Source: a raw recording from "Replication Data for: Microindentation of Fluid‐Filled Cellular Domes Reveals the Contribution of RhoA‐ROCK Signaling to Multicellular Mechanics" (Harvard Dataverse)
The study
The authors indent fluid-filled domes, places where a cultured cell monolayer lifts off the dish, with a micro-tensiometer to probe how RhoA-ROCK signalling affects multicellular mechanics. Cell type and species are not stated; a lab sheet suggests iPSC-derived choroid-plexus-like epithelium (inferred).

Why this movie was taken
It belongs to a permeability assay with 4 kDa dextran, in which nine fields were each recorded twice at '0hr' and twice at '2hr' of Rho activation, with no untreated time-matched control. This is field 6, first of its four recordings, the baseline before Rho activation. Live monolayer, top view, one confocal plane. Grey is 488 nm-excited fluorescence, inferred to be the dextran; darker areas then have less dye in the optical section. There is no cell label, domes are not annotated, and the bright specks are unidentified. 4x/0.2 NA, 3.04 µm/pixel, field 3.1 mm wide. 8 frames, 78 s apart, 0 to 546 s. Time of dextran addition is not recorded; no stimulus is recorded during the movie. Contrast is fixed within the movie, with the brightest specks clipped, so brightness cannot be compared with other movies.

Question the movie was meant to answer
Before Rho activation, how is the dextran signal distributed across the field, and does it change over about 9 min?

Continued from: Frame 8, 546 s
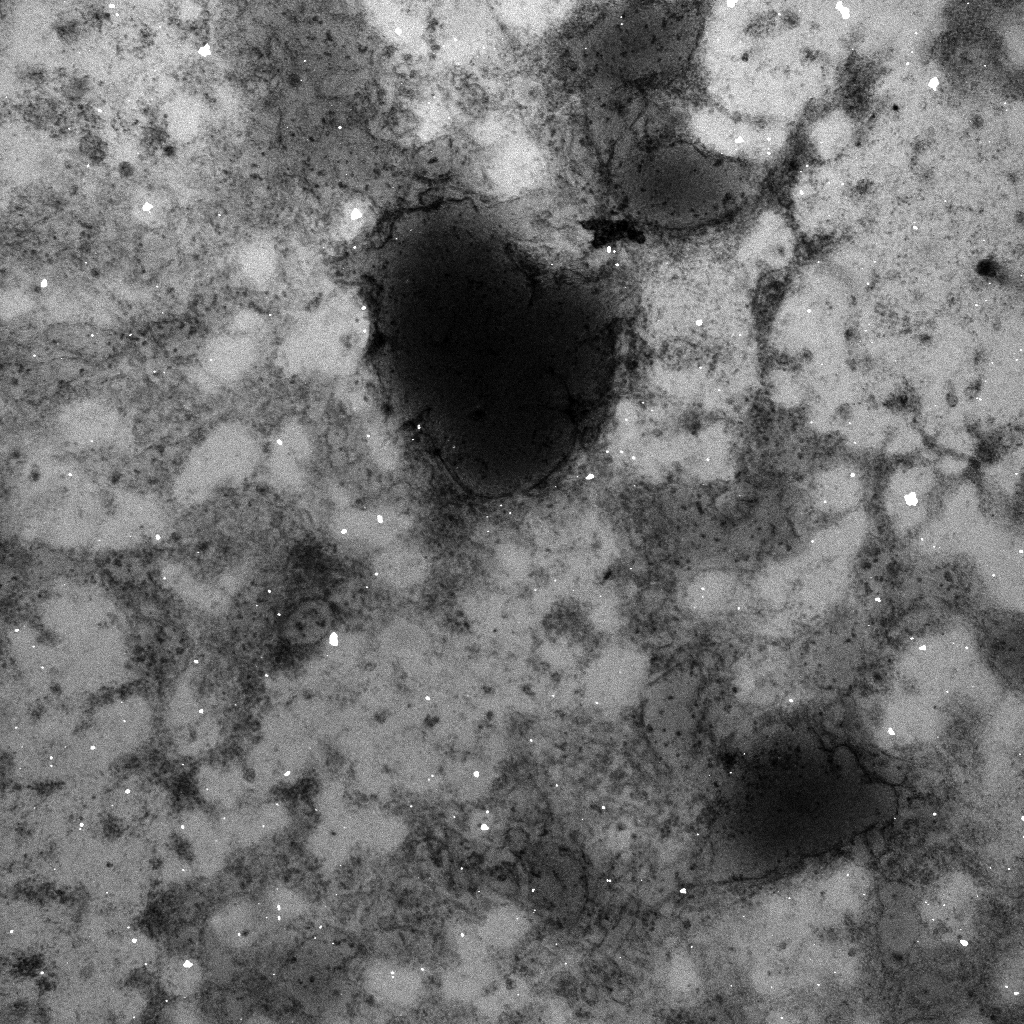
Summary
In dome-forming epithelia generally, tight junctions seal the cells while ion pumping draws water beneath the sheet, lifting it into fluid-filled blisters. RhoA-ROCK contractility tensions the sheet and can strain its junctions. No Rho activation is recorded here.

From 0 to 546 s, the presumed epithelial sheet holds three clear dextran-poor territories, the largest about 0.75 by 1 mm. Their outlines and graded shading persist, and their creases move by less than 3 µm, without visible swelling or collapse. Restricted exchange is the likely explanation, but a sealed lumen and a dye-displacing cell mass remain unresolved. Active pumping was not measured.

The rest of the sheet is equally static: a mottled oval beside the largest dome keeps its outline and texture throughout. Loose clumps drift unevenly, usually at 0.2 to 1.5 µm/s and up to about 2.8 µm/s, probably on currents in the medium. Most small specks near the domes stay fixed, but a few creep by tens of micrometres.

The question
Largely answered for distribution, partly for change. Before Rho activation, dextran is patchy: dye-rich areas lie among darker, mottled strands, and three presumed domes exclude much of the dye. Their interiors average about 18% (largest), 24% (lower) and 42% (upper) of the signal just around them, on this movie's display scale.

The pattern persists for 9 min. The whole field brightens by 4 to 5%, mostly in steps shared with neighbouring fields, so a change in illumination or detection is likely. Dome interiors brighten by 8 to 10%. The excess, 0.6 to 2.5% of the surrounding signal and mostly present by 156 s, may be slow dye entry, haze or detector background; the dimmest areas of other baseline fields show a similar excess.

The movie makes a gross breach unlikely, but does not exclude slow permeation, because the interval is short and the addition time unknown. One plane at low numerical aperture cannot show where the dye lies vertically. Without a time-matched control, later change could not be assigned to Rho alone.

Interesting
1. The presumed domes differ in darkness: the largest is darkest, the lower one next and the upper one brightest, with a sharply bounded territory above it about equally bright. This could reflect height, leakiness or age. The difference is clear; its cause is uncertain. Confocal z-stacks with a membrane dye, plus dextran time courses per dome, would separate these.

2. Branching creases at the margins, especially of the lower dome, stay stable for 9 min. They may be folded sheet, perhaps slack left by earlier deflation, or cell-dense ridges. Stability is clear; origin is a guess. Actin and ZO-1 staining, and longer imaging through dome collapse, would test it.

3. Two specks on opposite lower flanks of the largest dome creep outward, about 50 and 30 µm over the movie, while most of their neighbours stay fixed. This is probably not a dome effect: another speck nearby moves inward by about 20 µm, and specks far from the largest dome creep as much. Loosely resting debris nudged by near-surface flow is likely; the 50 µm drift, near 0.1 µm/s, is fast for epithelial cells, though other motile cells are possible. Faster imaging with inert beads and a live-cell nuclear dye would distinguish these.

